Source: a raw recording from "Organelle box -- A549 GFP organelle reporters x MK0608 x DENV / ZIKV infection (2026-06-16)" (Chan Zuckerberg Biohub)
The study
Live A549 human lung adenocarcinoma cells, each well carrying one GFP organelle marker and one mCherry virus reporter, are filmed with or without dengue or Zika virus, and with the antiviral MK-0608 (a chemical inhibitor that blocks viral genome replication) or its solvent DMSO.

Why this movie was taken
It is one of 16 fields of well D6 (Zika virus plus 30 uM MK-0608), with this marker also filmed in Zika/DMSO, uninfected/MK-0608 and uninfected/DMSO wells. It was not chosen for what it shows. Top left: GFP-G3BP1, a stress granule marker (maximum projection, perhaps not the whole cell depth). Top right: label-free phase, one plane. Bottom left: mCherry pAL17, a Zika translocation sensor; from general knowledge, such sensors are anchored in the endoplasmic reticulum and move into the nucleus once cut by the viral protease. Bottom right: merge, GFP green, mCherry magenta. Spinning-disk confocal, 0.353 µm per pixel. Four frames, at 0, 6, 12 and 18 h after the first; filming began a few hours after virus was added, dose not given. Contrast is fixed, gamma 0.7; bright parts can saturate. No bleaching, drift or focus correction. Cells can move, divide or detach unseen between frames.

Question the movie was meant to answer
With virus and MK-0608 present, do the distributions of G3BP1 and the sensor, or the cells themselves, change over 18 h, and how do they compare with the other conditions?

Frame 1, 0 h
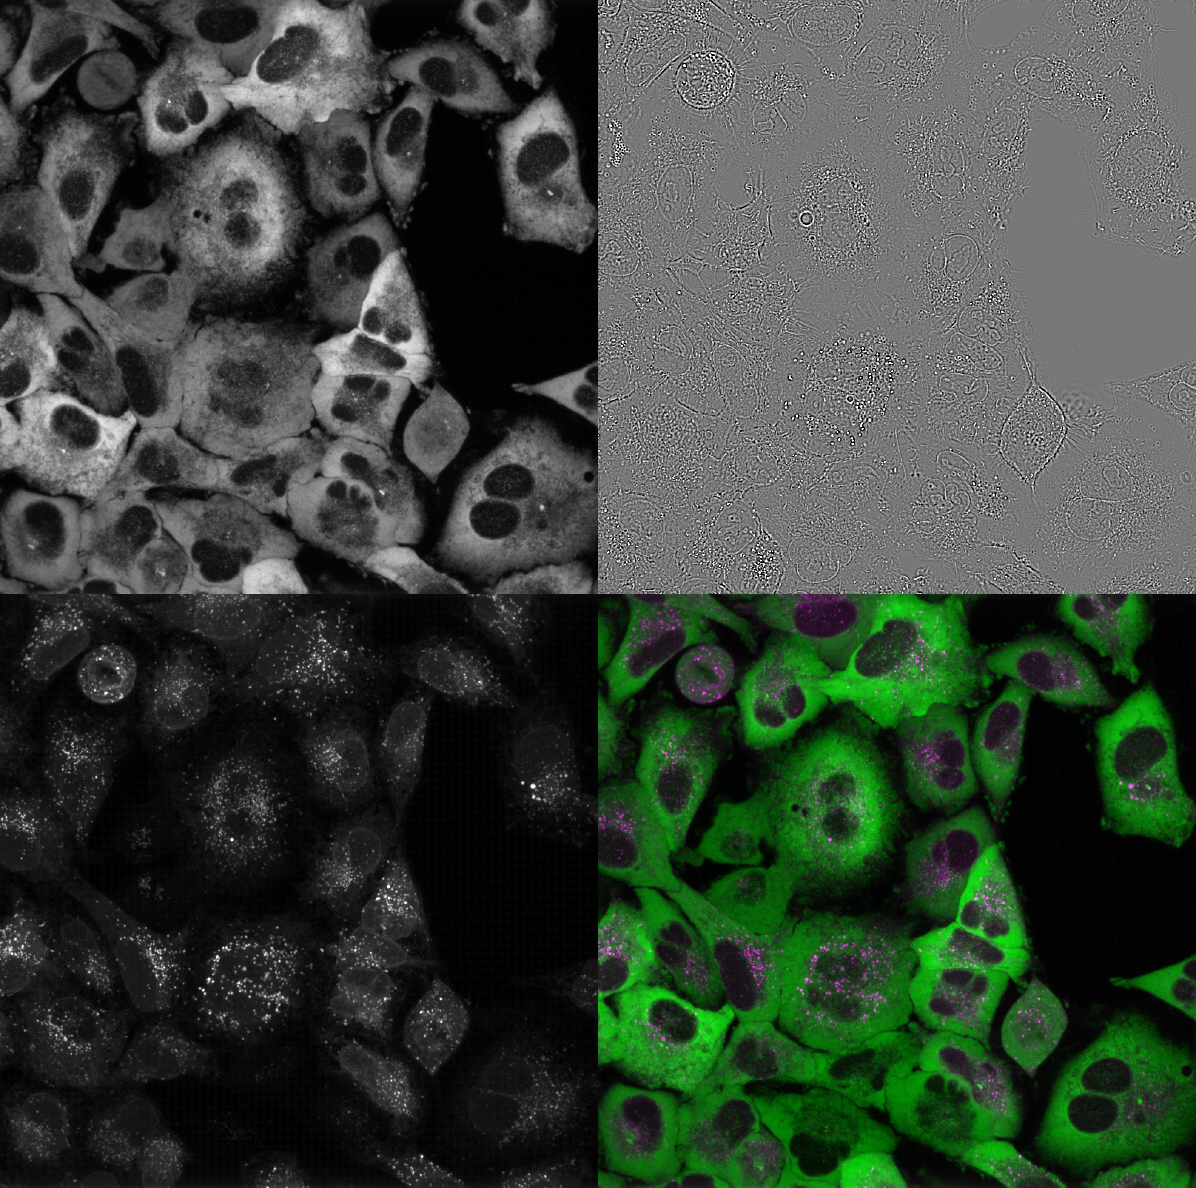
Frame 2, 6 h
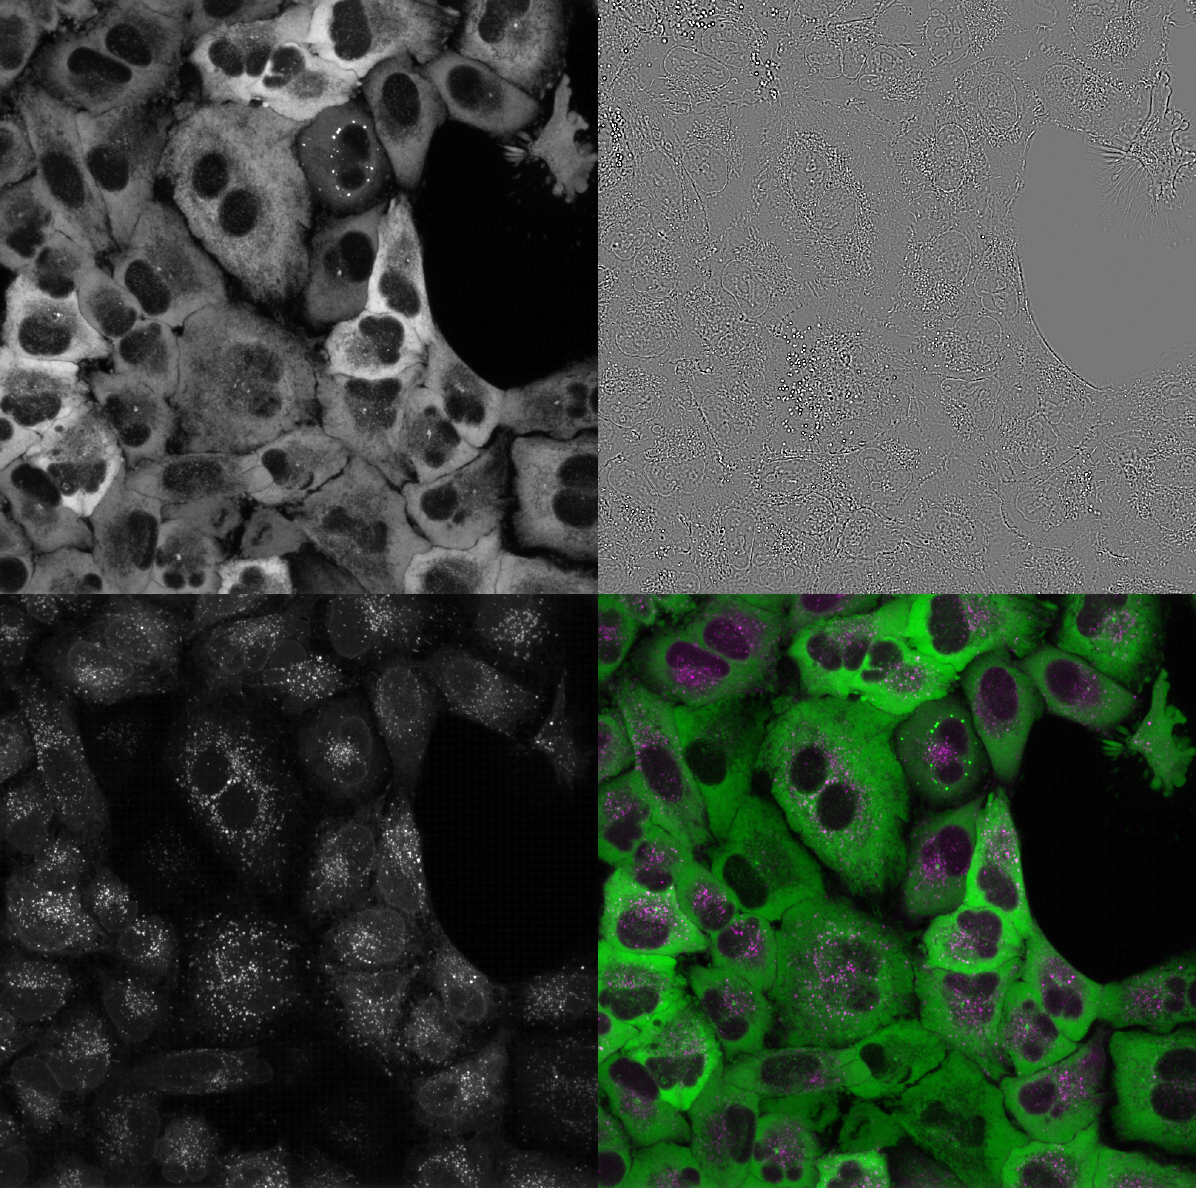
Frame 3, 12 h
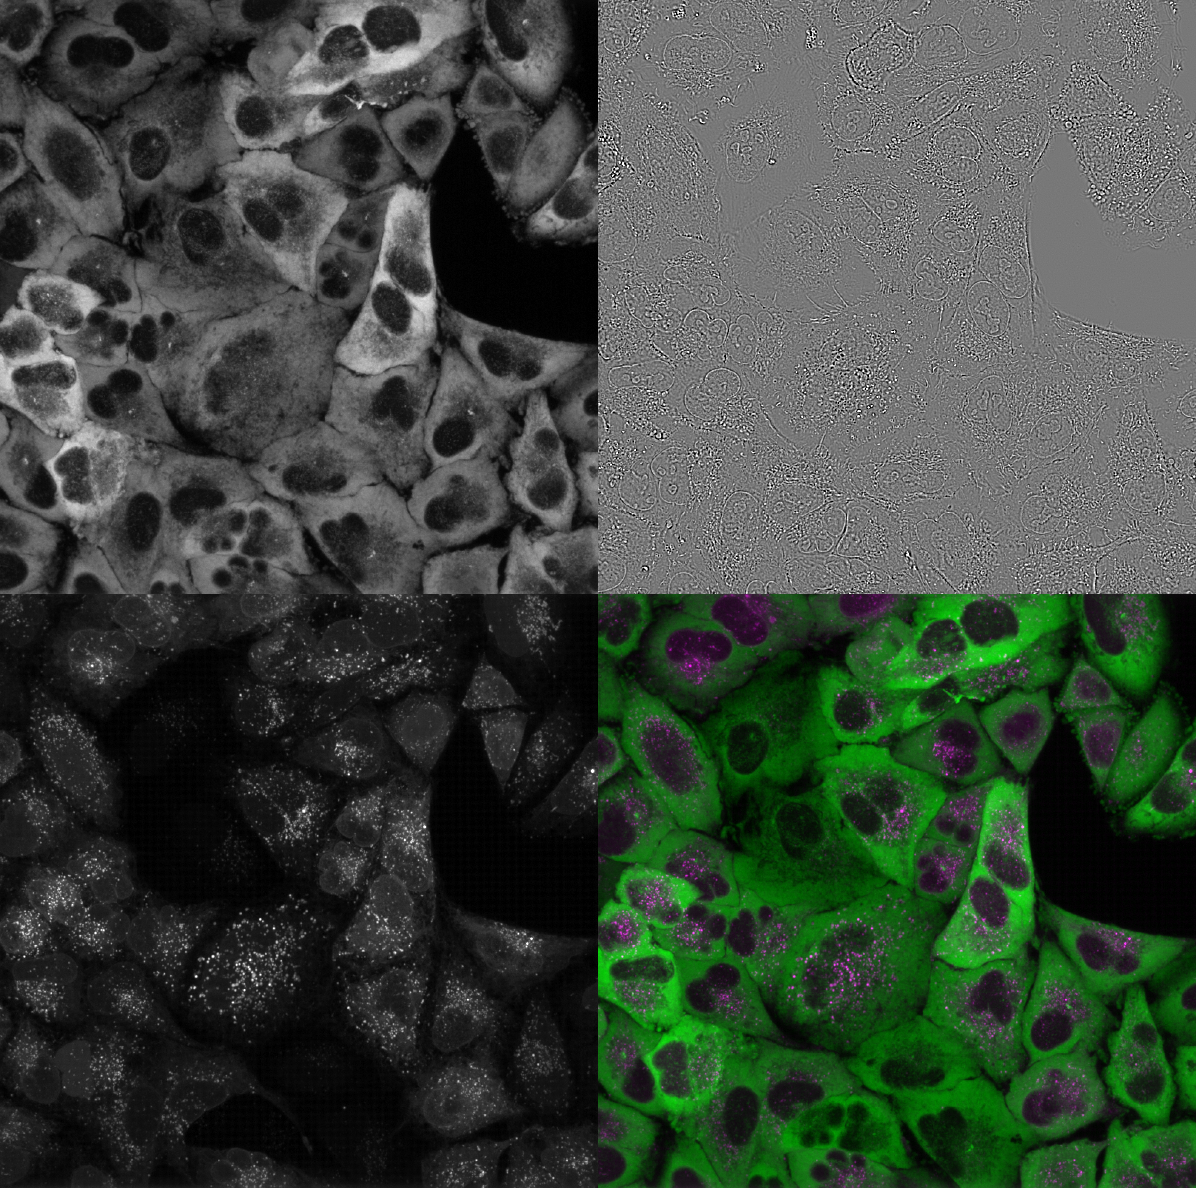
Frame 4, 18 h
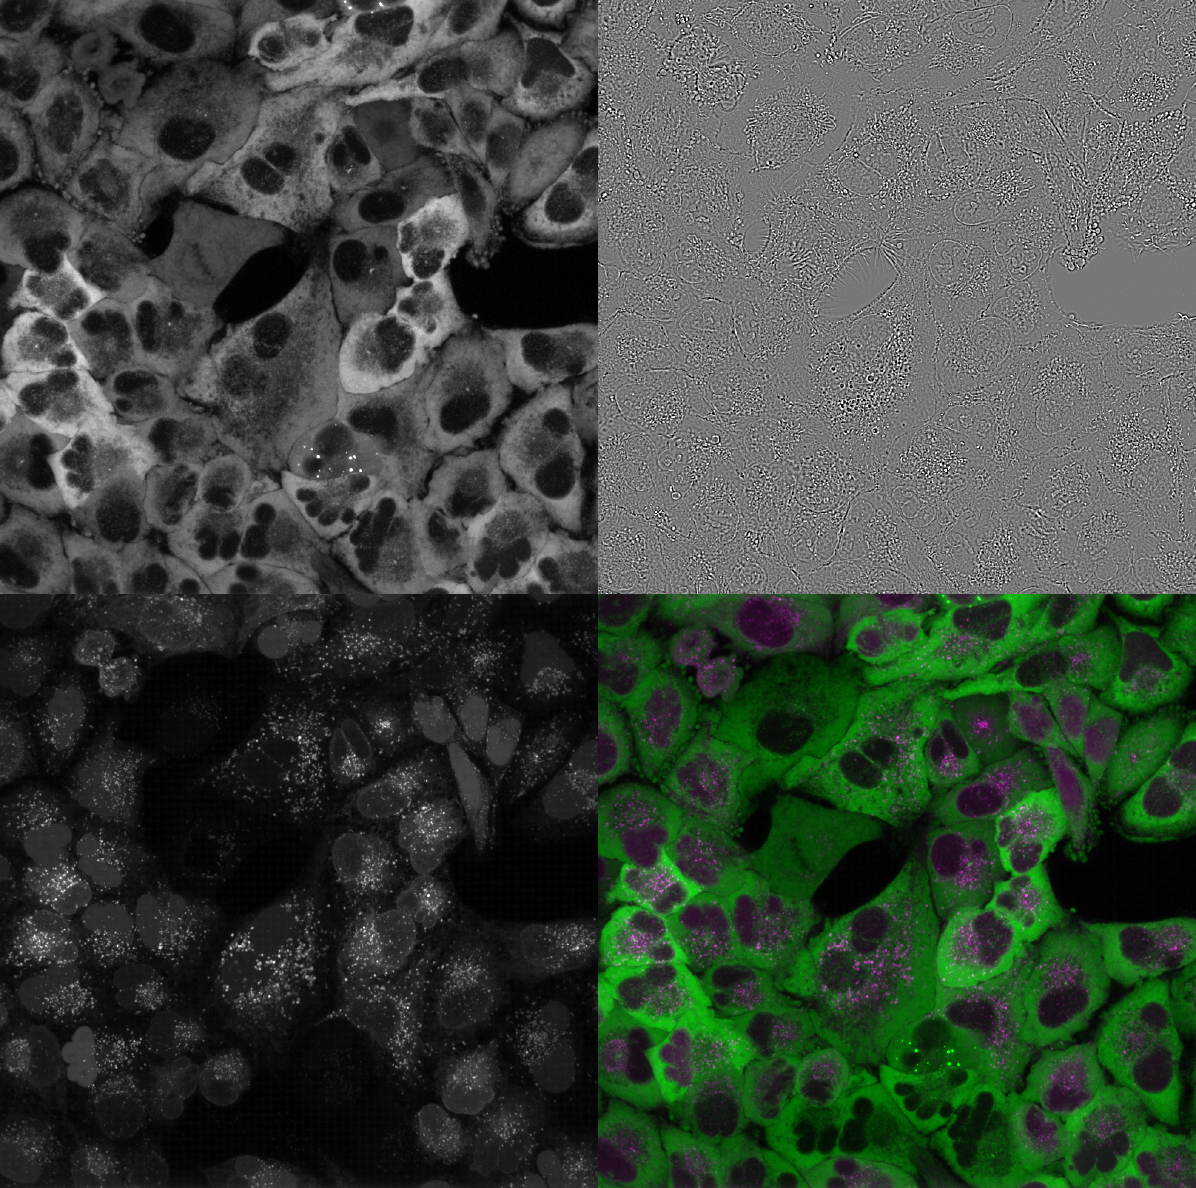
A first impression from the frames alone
Sensor fills many nuclei late, despite the polymerase inhibitor. Few nuclei exceed nearby cytoplasm by twofold through 12 h. By 18 h about a third do, while uninfected fields stay at 1 to 4%. The simplest reading is that enough viral genome is translated or copied under MK-0608 for protease to accumulate, only later than in Zika/DMSO. The steep rise after a flat period would fit delayed but roughly synchronous first-round infections crossing a detection threshold. It could also reflect falling drug activity or second-round infection. The frames show the sensor redistributing; replication itself is inferred.

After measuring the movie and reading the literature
Zika sensor trips late despite the antiviral drug
In two fields of Zika-exposed cells given the replication blocker MK-0608, the infection sensor was in few nuclei at 12 hours (9 of 115) but in many by 18 hours (58 of 177), while half the nuclei in an undrugged infected field were already filled at 12 hours, so the drug probably slowed infection rather than stopping it.

The cause is not tested here: there is no viral stain, titre, uncleavable sensor or second well. What can be tested is whether the sensor moves, when, and whether that needs virus.

From general knowledge, the sensor sits at the endoplasmic reticulum until the Zika protease frees it to enter the nucleus. MK-0608 blocks the viral polymerase, so few nuclei should fill. In the main field few do until 12 h; by 18 h smoothly filled nuclei are scattered across it.

Objects above a twofold nuclear/cytoplasmic ratio went from 7 of 60 at 12 h to 20 of 87 at 18 h in the main field, and from 2 of 55 to 38 of 90 in a second field of the same well. Zika/DMSO, the positive control, had 48 of 92 already at 12 h. Three uninfected fields, two with drug, pooled 10 of 257 at 18 h. In shuffled crops scored by eye, 13, 16, 19 and 0 of 24 were filled in main, D6_12, Zika/DMSO and uninfected+MK, so the ratio rule undercounts. Filling therefore accompanies virus in these fields and comes later than in the DMSO field.

Some results are weaker. The main-field rise after 12 h is p=0.088 over all objects and 0.0067 for large ones. D6_12 has an unexplained 7 of 46 at 0 h, then 0 of 52. Among large smooth-outlined nuclei, treated and DMSO fields do not differ at 18 h. The lag is thus secure at 12 h, but its length is not.

G3BP1 granules are mixed evidence. In D6_12 five of six granule cells at 18 h have filled nuclei by eye. In the main field one granule cell at 6 h has unfilled nuclei and another at 18 h is too sensor-dim to judge.

Incomplete inhibition is the likeliest cause. In Vero cells this compound lowered Zika RNA 1.7 log10 at 22 uM, though 11 uM almost blocked antigen. Translation of incoming genomes alone fits poorly, being early and modest in yellow fever. A second round cannot be judged: neighbour clustering also appears in an uninfected frame. A weaker inoculum in this one well remains possible.

The record has no paper. The nearest paper opened is PMC4862633; live protease-release reporters are also known. What is left as new is small: late sensor filling under MK-0608, in two of two measured fields of one well. In practice, late frames of this drug arm should not be treated as uninfected-like. Denser frames, all sixteen fields and viral staining would separate delay from escape.

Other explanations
1. Translation of incoming genomes only: about 7%. For: protease needs only translation. Against: in a replication-defective yellow fever reporter such translation appears within 90 min, levels off by 7 h and is modest (PMC7157815), unlike a rise after 12 h. Different virus and reporter.
2. Second-round infection: about 9%, could contribute. For: neighbours have similar ratios in the main field at 18 h (r=0.35, p=0.006) and D6_12 at 12 h (r=0.25, p=0.048). Against: absent in D6_12 at 18 h (r=-0.08); also seen in Zika/DMSO (0.32, 0.26) and in one uninfected frame (B6_8 at 12 h, r=0.28, p=0.018), so the test is not specific.
3. Falling drug activity or late addition: about 5%; a form of incomplete inhibition, untestable here.
4. Weaker inoculum in well D6, drug inert: about 7%. One well per arm cannot exclude it.
5. Drug, crowding or sensor leakage without virus: about 1%; three uninfected fields stay at 2-6% at 18 h.
6. Resistant virus: about 1% (inference). S604T resistance to 2'-C-methyl analogues is known in Kunjin virus.

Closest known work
Nearest: PMC4862633 (opened, passages). Same molecule (7DMA) and virus, in Vero cells: dose-dependent, incomplete RNA inhibition near this dose, RNA production from 10-12 h; antigen almost completely blocked at 11 uM. Differs: bulk or fixed readouts, no live sensor timing, not A549.
PMC9640912 (opened, passages): ER-anchored, protease-released nuclear reporter filmed live in dengue, onset about 8 h, half-maximum about 14 h. Differs: dengue, U2OS; no polymerase inhibitor in the passages read.
PMC12336820 (opened, passages): same reporter family; onset shifts about 4 h with cleavage site.
PMC12928577 (opened, passages): MK-0608 active against dengue in A549, fixed 24 h antigen staining.
PMC7157815 (opened, passages): replication-free yellow fever translation is early and modest.
Left as new: only the late filling of such a sensor under MK-0608 in A549 with Zika, in two fields of one well.

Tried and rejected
First GFP-hole segmenter missed many filled nuclei. Red-only segmenter called perinuclear clusters in uninfected cells. Loose granule counts per nucleus were dominated by constitutive spots. The cluster detector missed two granule cells in the main field and called a bright edge, so its zeros in uninfected wells are weaker than they look. Neighbour clustering is not specific to infection. My earlier "8 to 10 h delay" is withdrawn as a headline: it interpolates one DMSO field (7.4 to 10.6 h), and the 18 h gap shrinks in the by-eye and smooth-nucleus counts. Synchrony could not be tested.

Could projection, averaging or excerpting have made it? The caption does not state the mCherry projection. Perinuclear sensor over a nucleus can give false fill, as can division by dim cytoplasm near the black point; uninfected wells put such calls at 10/257 at 18 h. The same contrast and layout in all wells, and smooth fill seen directly, argue against an artefact. Saturation is at most 0.1% of pixels. Field choice could bias the size: 2 of 16 Zika+MK fields were measured.

